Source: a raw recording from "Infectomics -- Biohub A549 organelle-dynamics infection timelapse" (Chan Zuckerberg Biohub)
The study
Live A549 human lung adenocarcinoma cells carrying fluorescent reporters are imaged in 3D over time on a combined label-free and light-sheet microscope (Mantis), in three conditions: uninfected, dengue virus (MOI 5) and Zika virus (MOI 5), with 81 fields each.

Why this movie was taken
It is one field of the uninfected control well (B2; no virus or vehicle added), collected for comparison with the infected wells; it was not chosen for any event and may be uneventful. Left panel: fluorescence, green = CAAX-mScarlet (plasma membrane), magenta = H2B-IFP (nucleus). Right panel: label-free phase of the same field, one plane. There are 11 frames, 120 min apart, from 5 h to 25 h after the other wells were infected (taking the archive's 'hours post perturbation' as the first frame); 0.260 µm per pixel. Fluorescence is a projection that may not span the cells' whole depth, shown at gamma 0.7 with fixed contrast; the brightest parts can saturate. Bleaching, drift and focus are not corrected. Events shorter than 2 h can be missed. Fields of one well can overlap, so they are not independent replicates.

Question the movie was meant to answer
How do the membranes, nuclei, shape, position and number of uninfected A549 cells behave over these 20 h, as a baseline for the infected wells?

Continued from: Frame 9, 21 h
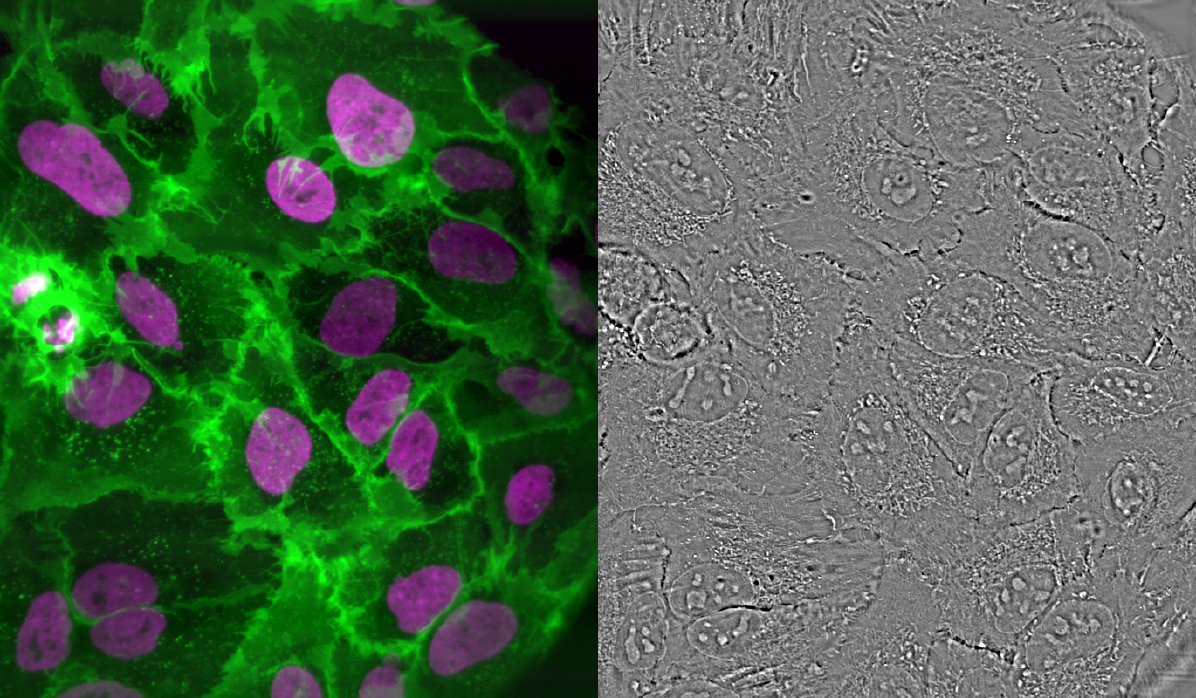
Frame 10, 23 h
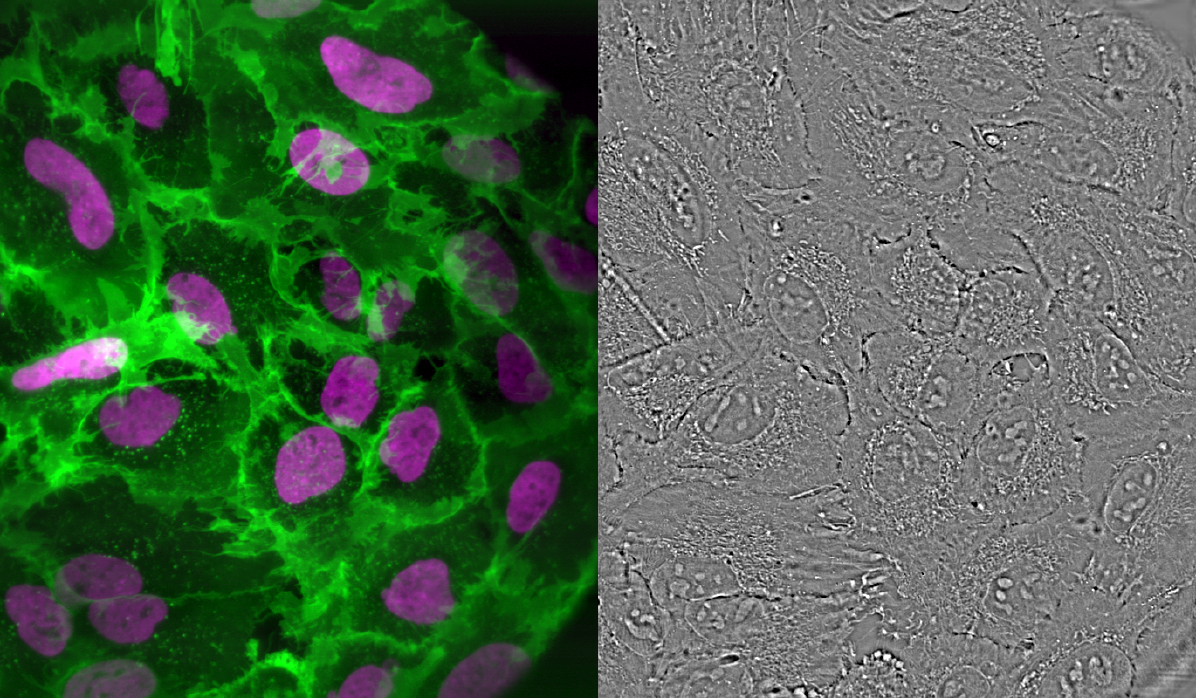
The sheet is still dividing and respreading. The H2B-dim cell in the former round gap has divided since 21 h: two nuclei, each a little under half the old one's projected area and with about half its H2B signal, lie about 14 µm apart with CAAX-rich membrane between them. Phase shows small flat cells there, as expected of early G1. A small hole nearby may have opened when mitotic rounding pulled on neighbours.

At the left edge, the compact chromatin has become smooth and the cells have flattened, which argues against apoptosis. However, the bright H2B now forms one long, slightly stepped body, about 30 µm long, with a single visible outline in phase. Its signal is roughly three-quarters of that before mitosis, between one daughter and two. Overlapping daughter nuclei, failed cytokinesis, or one daughter that left the field would all fit.

The daughters from 15 h have separated from about 15 to 21 µm, so they are now moving more independently. The upper-left nucleus has narrowed and bent, probably under cytoskeletal force, and the small chromatin body still sits at its nucleus's tip after another 13 µm or so of movement.

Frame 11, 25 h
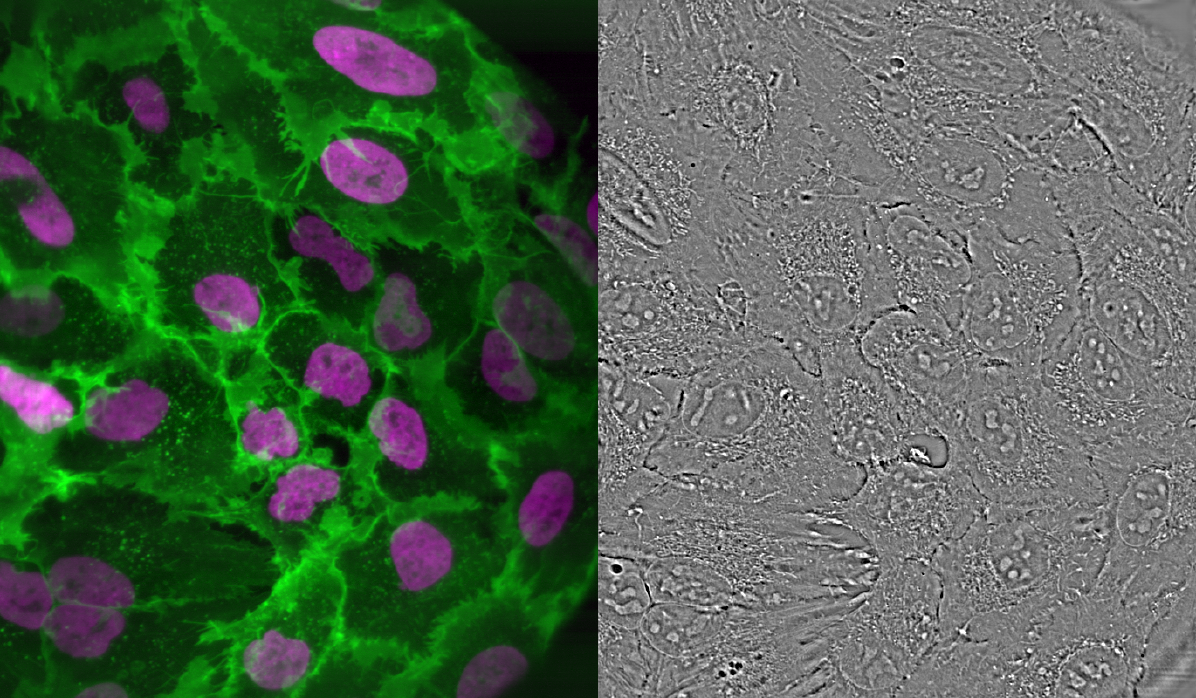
The cells are still cycling in a nearly closed sheet. The central cell, whose large nucleus lay below the paired daughters from 15 h, has divided: two smaller nuclei, about 18 µm apart and each with a little over half its H2B signal, now occupy its place. Their lobed outlines fit early G1, while chromatin and envelope are still expanding. A small hole has opened beside them, as expected if mitotic rounding pulled on neighbours; the hole present at 23 h has closed.

The H2B-dim cell's daughters have separated from about 14 to 25 µm. One nucleus is now dumbbell-shaped, probably from squeezing or cytoskeletal tension. The 15 h pair has hardly separated further.

At the left edge, the H2B-bright body is still single and partly cut off, so failed cytokinesis is not excluded. The small ring-like chromatin body still adjoins its nucleus, now on the side away from the left edge. Eight hours of contact through continued movement fits a bleb or a tethered micronucleus, without separating them.

Visible nuclei have risen from about 18 to 28 through division and entry from outside. No clear cell death was seen, giving a proliferating, motile baseline with reversible nuclear deformation.

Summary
These A549 cells fill space by actin-driven protrusion, adhesion and contraction, while division adds cells that must fit into the same sheet. At 5 h, smooth, taut margins and spiky fringes bordered wide open substrate. From 7 to 13 h, cells sent out ruffled lamellae and usually carried their nuclei forward afterwards, up to about 35 µm in 2 h. The central cell instead spread broadly by 11 h, and its nucleus followed only by 15 h. Progress was reversible: the round gap, nearly filled at 13 h, partly reopened at 15 h as one cell retreated and its neighbour divided, then closed by 17 h.

Division ran through the whole series. A prophase nucleus at 7 h was replaced by two nuclei at 9 h, and its neighbour was in prometaphase at 11 h. The 15 h division is the most completely followed: its daughters had flattened by 17 h and stayed close. Further probable divisions appeared at 19, 21, 23 and 25 h, and small holes beside two of them suggest that mitotic rounding pulls on neighbours. By 25 h the sheet was almost continuous, with about 28 visible nuclei against 18 at the start.

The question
The movie answers it partly. It clearly shows uninfected membranes ruffling, overlapping and retracting, and cells moving and spreading until most open substrate is covered (5, 11, 21 and 25 h). Nuclei change shape, and most keep smooth outlines and visible nucleoli, with no clear death. About nine cells apparently divided, six of them seen with condensed chromatin. The rise in nuclei is not a growth rate, because cells cross the field edge and some lineages are ambiguous. Two-hour sampling cannot time mitosis or resolve protrusion dynamics. One field with no infected comparison cannot define the normal range or show what virus changes.

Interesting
1. Nuclear lobes come and go, but small chromatin bodies persist: the lobed nucleus below the gap at 5 h rounded by 7 h, while the bottom nucleus kept its lobes and its chromatin body through 17 h, and another nucleus kept a ring-like body from 17 to 25 h. A similar body lay beside a probable daughter of the bottom cell at 21 and 23 h. The H2B gap at 5 h suggests a micronucleus, the later contact and low density a bleb. I am confident of the shapes, not the cause. Test with lamin and envelope markers, and myosin or microtubule inhibitors.

2. Two nuclei at the lower left stay pressed together from 15 to 25 h and could be taken for a binucleate cell. A membrane line and phase boundary run between them, each has its own organelle cluster, and they trace to two different mitoses (7–9 h and 11–13 h), so they are probably two cells; confidence is moderate. The single H2B-bright body at the left edge after the 21 h division is less clear, and failed cytokinesis remains possible. Test with the 3D stacks, a junction marker and faster imaging.

3. The broad lower-left cell shows phase streaks near its margin from 15 h, and at 25 h they form a fan ending at a curved edge. They are probably stress fibres anchored at adhesions, though membrane folds or retraction fibres are possible; confidence is moderate. Test with F-actin and paxillin labelling and traction-force microscopy.

